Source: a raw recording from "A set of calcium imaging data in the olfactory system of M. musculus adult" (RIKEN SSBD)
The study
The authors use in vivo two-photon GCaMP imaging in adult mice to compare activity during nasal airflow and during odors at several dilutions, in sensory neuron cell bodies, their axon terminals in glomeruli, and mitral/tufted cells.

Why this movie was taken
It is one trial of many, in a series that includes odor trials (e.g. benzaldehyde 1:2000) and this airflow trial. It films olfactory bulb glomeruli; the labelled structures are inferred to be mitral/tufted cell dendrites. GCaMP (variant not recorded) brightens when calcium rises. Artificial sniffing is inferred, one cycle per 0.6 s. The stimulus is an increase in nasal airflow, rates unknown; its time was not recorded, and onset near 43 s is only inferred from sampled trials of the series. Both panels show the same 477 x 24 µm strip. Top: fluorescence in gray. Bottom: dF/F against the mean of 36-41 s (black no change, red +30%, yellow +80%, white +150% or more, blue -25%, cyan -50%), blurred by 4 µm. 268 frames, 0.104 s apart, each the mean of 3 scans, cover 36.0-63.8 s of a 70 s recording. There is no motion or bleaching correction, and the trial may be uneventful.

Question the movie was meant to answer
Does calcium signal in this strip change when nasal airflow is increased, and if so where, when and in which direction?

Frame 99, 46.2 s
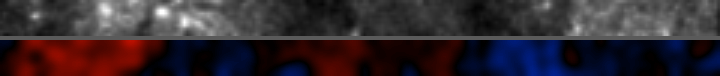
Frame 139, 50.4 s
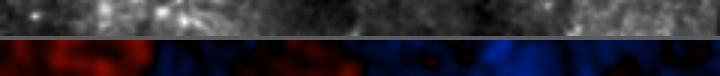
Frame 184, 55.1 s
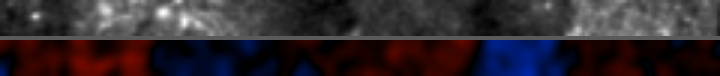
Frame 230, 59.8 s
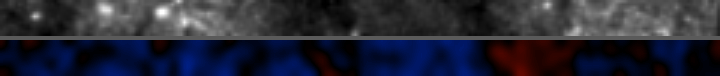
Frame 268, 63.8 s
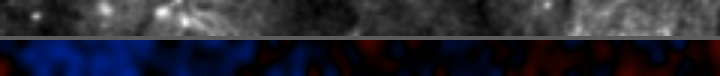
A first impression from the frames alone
Abrupt post-stimulus undershoot below resting level that outlasts the presumed airflow offset by seconds. Seen: after a last normal peak near 55.5 s the dim block falls within about one cycle to about 9% below baseline and stays low until about 61 s. The outer tissue drops at almost the same time and is still low at 63.8 s. The kymograph shows a sharp change to negative values, unlike bleaching or slow drift. Inference: at rest these tufts carry a tonic calcium component that can be removed, so a period of stronger airflow leaves receptors adapted, synapses depressed or inhibition prolonged. The on-response averages 24% and the off-response only 9%, so the system does not behave as a symmetric linear change detector. An airflow off-response could signal sniff strength relative to recent history.

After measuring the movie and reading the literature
Smell-centre activity dips when extra airflow stops
In one recording from one mouse, three patches of the smell centre that brightened when nasal airflow was raised later dropped about 3-9% below their resting level for several seconds, while one neighbouring patch that had dimmed rose above rest, at about the time the extra airflow is thought to have ended.

When stronger airflow through a mouse's nose stops, do bulb glomeruli simply return to rest? In this single trial they do not, although the end of airflow was not logged and the cause cannot be tested here.

The strip contains six glomerulus-like regions with separate time courses [11, 12]. Three brighten at 43.3-43.5 s (the two named by the first reader and a narrow one between them) and fade to +1-2% by 52-55 s. At 55.4-56.0 s all three fall below rest [12, 20]. The dim block stays near -8% to 61 s and mostly recovers by 63 s; the outer region stays at -6 to -8% [12, 16]. All blocks after 56 s lie outside the resting range [34]. Against only the last 2 s of rest, however, the outer region's drop is just 3-4 points [34]. The image does not shift laterally and the gray panel shows the drop too [15, 31]. Averaging three scans and blurring by 4 um could not create it; the excerpt ends at 63.8 s, so full recovery is unseen.

The first reader missed a neighbouring region that airflow suppressed by 6-8% and that rises 5-6% above rest afterwards [12]. Its rise is about 1.5 s late and irregular [34]. Thus 4 of 4 clearly responding regions reverse sign, and the on and off maps are inverse (r = -0.86; pre-stimulus shams -0.20 to +0.79) [17, 34]. The other two regions do not fit cleanly: one falls with hardly any airflow response and starts before the presumed offset, one is mixed [20, 34]. A small shared dip therefore contributes to the first 2 s.

The benzaldehyde trial of the same field supplies a timing reference: same start, end at 55.05-55.35 s in most fits, about one sniff earlier than the airflow step [20]. There, 4 of 6 regions settle opposite to their response; the dim block does not [34]. Rebound is not special to airflow.

Sniff-locked modulation keeps its 0.6 s period and about three quarters of its resting amplitude [16].

The best explanation is an ordinary post-stimulus rebound from adapted input or prolonged inhibition (about 62%, inferred). The main rival is that delivered flow dipped below its earlier rate (about 20%). The claimed 24% versus 9% asymmetry compares an initial peak with a level reached from an adapted plateau, so it says little about change detection.

The nearest paper I opened reports OFF responses and rebound after odor in juxtaglomerular neurons [24]; decrement-sensitive mitral/tufted cells [25] and airflow-dependent resting calcium [19] are also in print. I found no report of an undershoot after an airflow step, but the likely source and the closest airflow-imaging paper could not be read [14, 26]. I rate it a real, modest new case of a known kind.

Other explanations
1. Delivered flow falls below its earlier rate when the step ends (valve or vacuum transient, lower set-point). For: it would also invert the map and lower the sniff-locked amplitude. Against: recovery differs between regions (G3 mostly by 63 s, G1 not), G4 lags, and opposite after-effects also follow odor [12, 16, 34]. About 20%; needs a flow log, not available.

2. Chance slow fluctuation or brain-state change. For: single trial; G1 dipped to -5.1% before the stimulus [16]; G2 and G5, hardly airflow-responsive, share a small dip at 56-58 s, and G2 starts early [20, 34]. Against: G1, G2b and G3 step within about 0.6 s beyond all sham windows [20]; a uniform change would not raise G4. About 12% as the whole cause; as a contribution to the first 2 s it is likely.

3. Focus change, motion or bleaching. Against: shift at or below 0.1 um, image correlation 0.990-0.995, G4 rises, G3 recovers [12, 15]. About 5%. There is no calcium-independent channel, so axial motion is not fully excluded.

4. Display, averaging or excerpt. Each frame averages 3 scans and dF/F is blurred by 4 um; neither can create a drop lasting seconds, though averaging limits timing to about 0.1 s. The 36-41 s baseline does influence size (see G1) but not the step. The excerpt starts at 36 s and ends at 63.8 of 70 s, so slow earlier trends and final recovery are unseen. The gray panel shows the drop too [31]. About 1%.

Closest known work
Nearest opened: PMC3578271 (passages opened), juxtaglomerular neurons in vivo: OFF calcium responses whose latency follows stimulus duration, and rebound firing above rest after odor inhibition in 4 of 7 neurons. Same: offset-locked responses and rebound opposite to the response. Differs: odor not airflow, interneurons, rebound upward. Left as possibly new: an undershoot after an airflow step, seen in one trial.

PMC6397952 (passages opened, 25): some mitral/tufted cells signal increments or decrements of odor concentration, independent of step duration; adaptation is a proposed mechanism. Same: history-dependent response to a stimulus decrement. Differs: odor, spikes, no undershoot lasting seconds in the passages read.

PMC13116878 (passages opened, 19): resting glomerular calcium depends on airflow-driven sensory neuron spiking; plugging a nostril lowers it. Same: a removable airflow-dependent component, the first reader's premise. Differs: tens of minutes, not a rebound.

PMC4585128 (passages opened, 27): glomerular odor responses are reduced for minutes after 30 s of odor; title attributes this to reduced peripheral input. Same: adapted afterwards. Differs: tests later responses, not resting level.

PMC12506969 (passages opened, 23, 32): airflow discrimination and bulb inhibitory neuron calcium; no offset undershoot in the passages found.

PMC7378796 (passages opened, 33): sniff-locking in the bulb, including in GCaMP signals. PMC3027679 (opened, 30; only methods matched). PMC3610170 (passages opened, 28): apparent odor-offset responses can follow sniff bursts; the constant cycle period here argues against that.

Not readable: PMC6596515, cited as Wu et al. 2017, J Neurosci, airflow patterns in the bulb (26), and Iwata et al. 2017. Both could contain this.

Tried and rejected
Lateral drift, slow bleaching-like drift, display scaling and a change in sniff period were tested and rejected as causes [15, 16, 17, 31]. A uniform drop was rejected as the whole cause because G4 rises, but a small shared dip at 56-58 s was kept as a contribution [12, 34]. The odor trial was tried as a no-effect control but carries its own rebounds, so it is a timing reference, not a negative control [12, 20]. Airflow-off and odor-off maps are not alike (r = 0.09), so the off pattern is not a fixed property of the field [17]. The first G4 sham test was inconclusive because its windows included G4's own later changes; it was repeated with shams before the offset [20, 34]. The first decoding and registration scripts failed and were rerun [8, 13].

